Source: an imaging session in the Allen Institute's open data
# How the picture in a running mouse's visual cortex changes with its feet and eyes

This mouse ran for almost the whole hour of a visual task. When the picture changed, and sometimes when it did not, the mouse braked hard, halving its speed in about a fifth of a second. That is shorter than a single flash of the picture, so the same flash could begin in a running animal and end in a nearly stationary one.

The habit exposes something about the upper layers of primary visual cortex. One set of excitatory cells here answers when a picture appears, and a largely separate set answers when it disappears. When the mouse braked at an unchanged picture, the first set responded normally, while the second, a quarter of a second later, lost 70% of its response to its preferred pictures. Meanwhile a slow drift of the eye could hand a picture from some cells to others. And one neuron entered a state of high calcium and stayed there for 55 minutes.

## The circuit and the experiment

Excitatory cells in layer 2/3 of primary visual cortex combine input from the thalamus and layer 4 with local inhibition and signals about the animal's state, and send the result to higher visual areas. They are known to fire sparsely. This session followed 98 of them, 175 micrometres deep, in a four-month-old female mouse carrying the calcium indicator GCaMP6f. Only cells active at some point were outlined, and a few of the outlines are probably dendrites. The cell with the long calcium rise is treated separately, so counts below are out of 97.

The head-fixed mouse watched one of eight natural pictures flash for 250 ms, every 750 ms, with grey in between. Licking within about three quarters of a second of a change of picture earned water. Now and then a flash was left out. The mouse had learned the task on other pictures, and this was its third session with these, so they were no longer new but not long familiar. Five minutes of grey screen came before and after the task, followed by ten showings of a 30-second film. The mouse ran for 92% of the task, at a median of 32 cm/s, and for as much of the grey screen.

"Activity" below means the summed size of calcium events, a stand-in for firing that misses many single spikes. Group figures pool cells, so the strongest count most. That matters here, because six cells supplied half of all activity during the task.

## Cells for the picture, its ending and the grey between

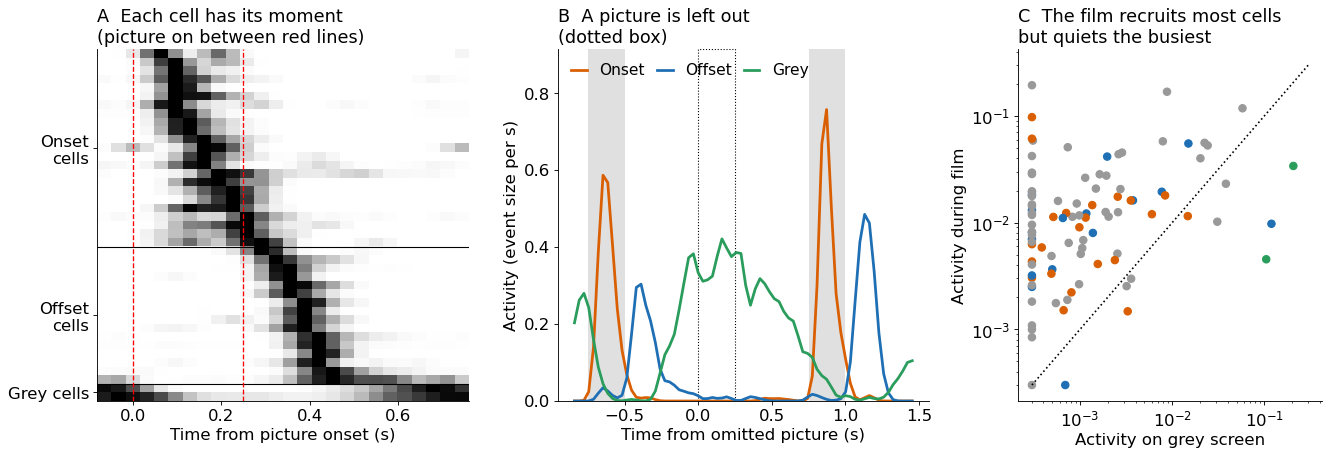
**1. A picture's disappearance has its own cells.** By a strict criterion, 23 cells responded reliably while a picture was on, and 16 responded just after it went off (panel A). Only one belonged to both groups, and for different pictures. Onset responses were centred a median of 160 ms after the picture appeared, offset responses 140 ms after it vanished. The slowest onset cells shade into the fastest offset cells, so the border is not sharp. Most were choosy: 21 of the onset cells and 14 of the offset cells met the criterion for just one picture, although the three most active offset cells each gave some response to several.

The ending was no minor echo. On repeated flashes, the whole population produced 1.5 times as much activity in the quarter second after the picture as during it, or 1.1 times without one very active cell. The offset pattern identified the picture on 37% of held-out flashes, against 44% for the onset pattern and 12.5% by chance. But a readout trained on onsets scored only 13% on offsets. The circuit thus describes each picture twice, in different cells.

The likely reason is simple. When a picture gives way to grey, its dark patches brighten and its bright patches darken, which resembles a brief showing of its negative. That should suit different receptive fields. Rebound from inhibition could also contribute. The offset cells do need a real picture: after an omitted flash their activity was 2% of normal (panel B).

**2. A few cells own the blank screen.** Two further cells, called grey cells here, were suppressed by pictures. They began to recover about 250 ms after each picture ended, peaked just before the next, and were shut down again within about 100 ms. When a flash was omitted they carried on, supplying 63% of all activity in the gap. One held roughly steady, while the other climbed for another 200 ms and then faded. Both were already active before the picture was due, so they give no clear sign of detecting a broken expectation. Electrical recordings in this task led to the same conclusion about visual cortex (Science Advances, 2025, PMC12094227).

These two cells and one offset cell also produced 56% of the activity during ten minutes of plain grey screen, when 26 cells had no detectable event at all. Spontaneous activity was therefore mostly the work of a few specialists, and bore little resemblance to picture responses. The 23 onset cells together contributed just 7% of it. Nor did it come in shared waves: the median correlation among the 16 cells active enough to compare was zero.

In the gaps between flashes, the grey cells depended strongly on running. One was practically silent at low speed. The other was six times more active above 40 cm/s than below 10 cm/s, although on the steady grey screen speed made little difference to it. This profile resembles that of VIP interneurons, which are active during running and suppressed by high contrast (eLife, 2020, PMC7591255). Those interneurons can free excitatory cells from inhibition. A reasonable guess is that the grey cells ride on that release until the next picture recruits inhibition again.

**3. The film changes which cells are active.** During the film, the three cells that dominated the grey screen fell to 11% of their former activity, while the rest of the population rose sixfold (panel C, coloured as in B, with unclassified cells in neutral grey and silent cells at the edge). The fall was just as deep when only running periods were compared.

Nearly half the cells responded at repeatable moments in the film, and about 60% of these had shown no reliable response to any of the eight pictures. Much of their silence during the task therefore probably reflects narrow tuning. Eight still pictures can easily miss a cell's preferences, whereas a moving scene offers many more chances. The film also came last, with a wider pupil, so arousal or light level may have helped.

## A change, a stop and a lost response

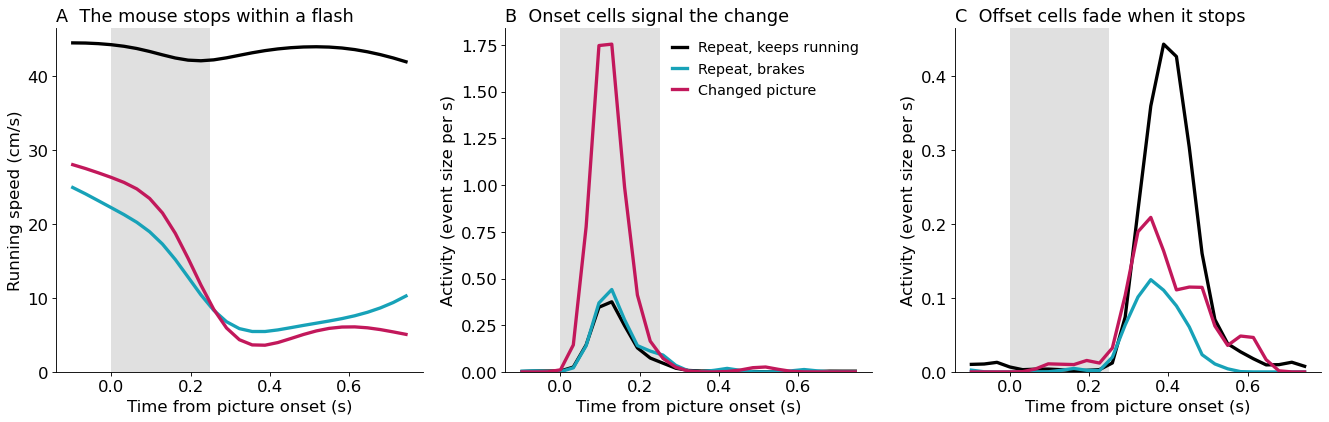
**4. Onset cells signal the change, and the feet respond more faithfully than the tongue.** When their preferred picture arrived as a change, onset cells were 4.6 times as active as when it had been repeating (95% interval 4.0 to 5.1; panel B), and 17 of 23 cells showed an increase. The ratio was 3.9 across all cells without any selection, and 4.3 when eye position was matched. Calcium events exaggerate such contrasts, and the rise in the cells' brightness gave a ratio of about 2.5. The advantage was gone by the next flash, by which time the mouse had also stopped.

Such enhancement is standard in this task and is usually attributed to adaptation of the inputs carrying the repeated picture. Recovery from adaptation would also explain why the response after an omitted flash was 2.2 times that to an ordinary repeat, though only 1.5 times that to the repeat just before the gap. The mouse often treated the returning picture as a change, licking at 40% of those flashes against 12% of ordinary repeats. However, its mistaken licks at ordinary repeats came with almost normal onset responses, so a surge in these cells is not required for a lick.

The mouse was impatient, ending 449 of 684 trials by licking before any change. Of the 201 scored changes, it caught only 125. Yet it braked to below 5 cm/s on 190 of them, something it did on just 7% of ordinary repeats. In 52 of the 76 misses it stopped and then licked between 0.73 and 1.0 s, narrowly too late for the reward. Onset responses were as large on misses as on hits. Most misses in this session were thus slow actions following a change that both the cortex and the mouse had registered.

**5. Offset cells lose most of their response within one flash of braking.** Offset cells behaved in the opposite way at a change, falling to about half their usual response to their preferred picture (panel C). Three of the strongest fired on 28% of their preferred repeats during steady running and on none of 79 opportunities at a change, while the most active of all fired as much as ever.

It would be tempting to conclude that offset responses need repetition to build up. The mouse's own errors argue against that. On 202 flashes it braked although the picture had not changed (panel A). Offset responses to preferred pictures then dropped to 30% of their size during steady running (interval 11 to 55%), and fell in 14 of 16 cells. The most active cell was again hardly affected, and over all cells and pictures the activity after the flash fell by only about a third. Onset responses to such flashes were intact, at 116% (88 to 154%). Stopping is enough to account for the loss at a change.

Timing probably explains why the onset cells escape. They fire before the stop has taken hold. On the 57 flashes that found the mouse already nearly still, both groups were weak, with onset cells at 39% and offset cells at 26%. Recovery was as quick as the loss. On the flash after a mistaken stop, as the mouse sped up again, offset responses rebounded to 1.9 times normal. They followed changes of pace as well as speed itself: between 20 and 40 cm/s, they were 2.6 times as large when the mouse was speeding up as when it was slowing.

Several other explanations fit poorly. The mouse was usually slowing before it braked, and offset responses to the preceding flash were already down to 70%. But against flashes with the same starting speed, braking still cut them to 21%. Matching eye position left them at 23%. Licking without braking left them near normal, and the few stops without a lick roughly halved them, though the two acts usually came together and are hard to separate. The brain does shift during a stop, but these cells' resting brightness changed by only a few percent, which argues against their slipping out of focus.

Running is known to amplify responses in this layer. Release from inhibition through VIP interneurons is one proposed route, though interneuron recordings show that it is not the whole story (eLife, 2016, PMC5030095; Neuron, 2018, PMC5946730). This session suggests that the amplification tracks the effort to run, and can be withdrawn within a few hundred milliseconds. Cells that barely reach threshold would turn a modest loss of drive into silence. An active suppression tied to the command to stop would look much the same.

## The eye chooses among the cells

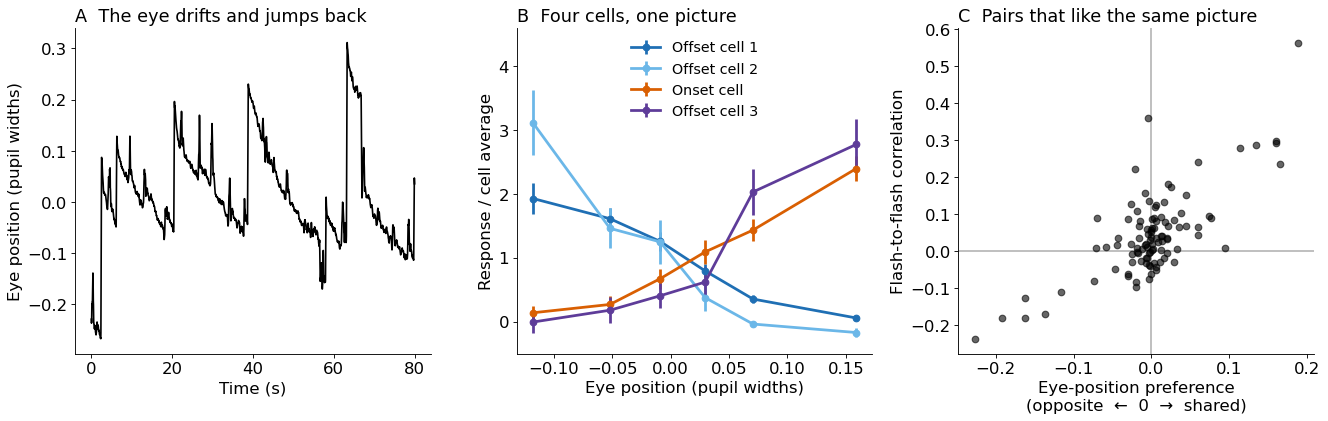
**6. Eye position shapes which cells respond, and which appear to act together.** The eye moved in a sawtooth, drifting horizontally for seconds and then jumping back (panel A). Its usual range was about a third of the pupil's width. Over that range, the responses of 24 of the 38 picture cells varied with its position. One onset cell fired on 77% of its preferred repeats when the eye was in the outer fifth of its range on one side, and on 9% at the other side. Eye position predicted 44% of that cell's flash-to-flash variance on held-out trials, while running and pupil size predicted less than 1%. This was an extreme case. Among the 11 strongest responders, eye position explained 12% on average, and running with pupil size 6%.

Cells that preferred the same picture could prefer opposite eye positions (panel B), which a general rise in arousal would not readily produce. As the eye drifted, an unchanging picture passed from one subset of cells to another. The probable mechanism is that the drift slides the picture's edges into some receptive fields and out of others. Receptive fields were not mapped, so a direct signal about eye position is not excluded.

This handover left its mark on the cells' shared variability (panel C). Across 102 pairs preferring the same picture, flash-to-flash fluctuations were only weakly correlated, averaging 0.04. But similarity of eye-position preference, measured on half the trials, predicted a pair's correlation on the other half (r = 0.48 and 0.70 for the two halves, or about 0.3 without a handful of cells that shared one picture). Among clearly eye-sensitive cells, 14 pairs favouring the same side averaged 0.23, and 14 favouring opposite sides averaged −0.06. Allowing for eye position reduced these to 0.15 and 0.02. A recent preprint reports that eye movements explain nearly all shared variability in the foveal visual cortex of marmosets (bioRxiv, PMC13738441).

Here they explained only part. Two offset cells, separated by almost half the width of the imaged field, were correlated at 0.56, and still at 0.47 after allowing for the eye. They may share input or excite each other. On the grey screen both were virtually silent, so their partnership showed only when the picture called on it.

## One cell that would not switch off

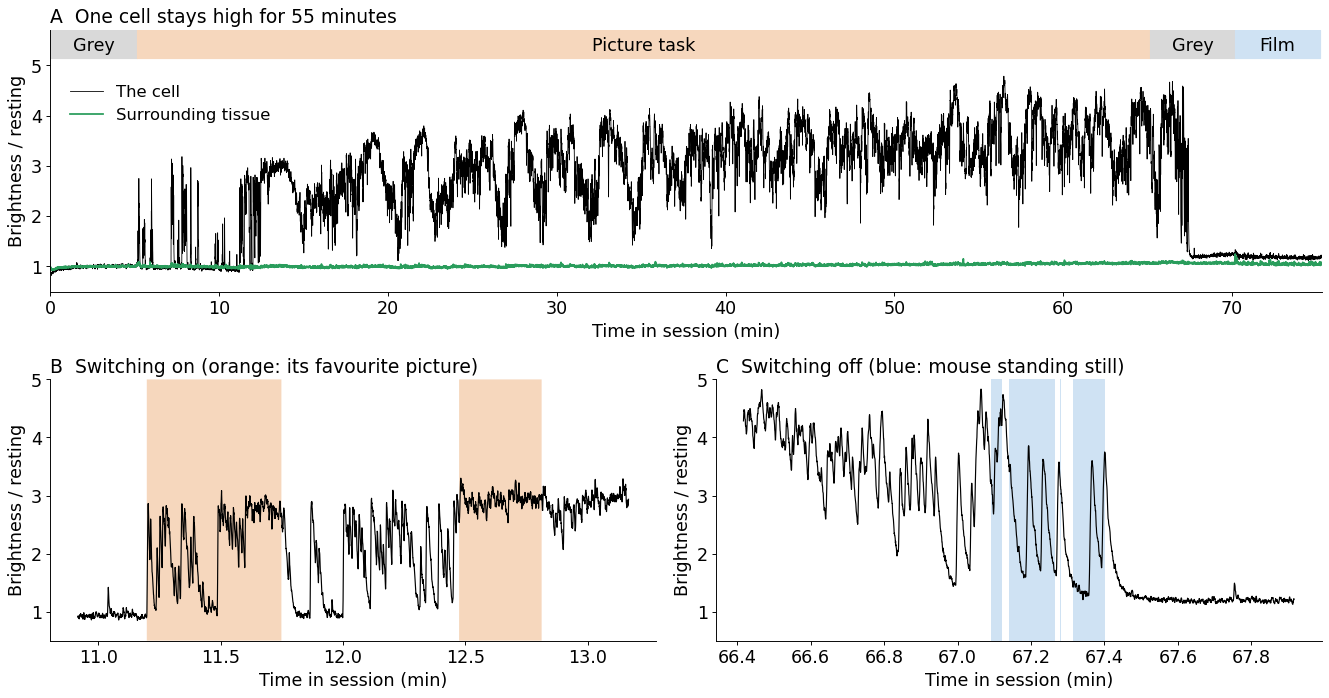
**7. A neuron held high calcium for 55 minutes and then fell quiet.** This cell began as an ordinary, if vigorous, picture cell. It was quiet on the grey screen and gave large, brief responses, chiefly to one picture. About six minutes into the task, during a long run of that picture, its responses fused into a plateau (panel B). It dropped back briefly and fired in bursts. Around the time the picture next returned, it rose again and stayed up.

From then on its median brightness was 3.2 times its resting level, and it was above 1.5 times that level for more than 99% of the time (panel A). The surrounding tissue brightened by only 2% and its three nearest neighbours by 2 to 6%, so neither focus drift nor a disturbance of the whole field explains it. The cell still followed the flashes, but lost most of its selectivity. Earlier, its favourite picture had raised its brightness by 75% of the resting level, the next two by about 25%, and the weakest three by 2% or less. Now all eight added between 16 and 33%. Saturation of the indicator could account for the smaller best response, but not for the new responses to previously ineffective pictures.

The state outlasted the task by more than two minutes. It then broke into separate bursts and ended (panel C). The last bursts coincided with about 15 seconds of standing still, although the break-up had begun before the mouse stopped. The cell stayed about 20% above its original resting level for the remaining eight minutes. It gave no large response to the film, so whether it was working normally again is unknown.

The cause is also unknown. In slices of rat prefrontal cortex, cholinergic stimulation lets layer 2/3 cells sustain plateaus and keep firing after their input ends (PLoS One, 2024, PMC11630621). Sustained hard running might provide similar conditions. Alternatively, the cell may have been stressed by the imaging or by the indicator. Abnormal cortical activity has been reported in a minority of mice of this genotype, though as widespread events (eNeuro, 2017, PMC5604087). This is one cell, and its calcium need not mean continuous firing. What it shows is that a neuron can spend most of an hour in such a state and come out again.

## What this adds up to

In this one field in one mouse, the flashes engaged three sets of excitatory cells in turn: those that marked the picture's arrival, those that marked its departure, and those that filled the grey. The arrival carried the change signal, early enough to precede the stop. What followed depended heavily on what the mouse did next, and the particular cells involved depended on where its eye had drifted. These are correlations, and a mouse that ran less might show little of the braking effect. For this animal, the cortical response to the end of a picture already bore the mark of a stop made while that picture was on the screen.

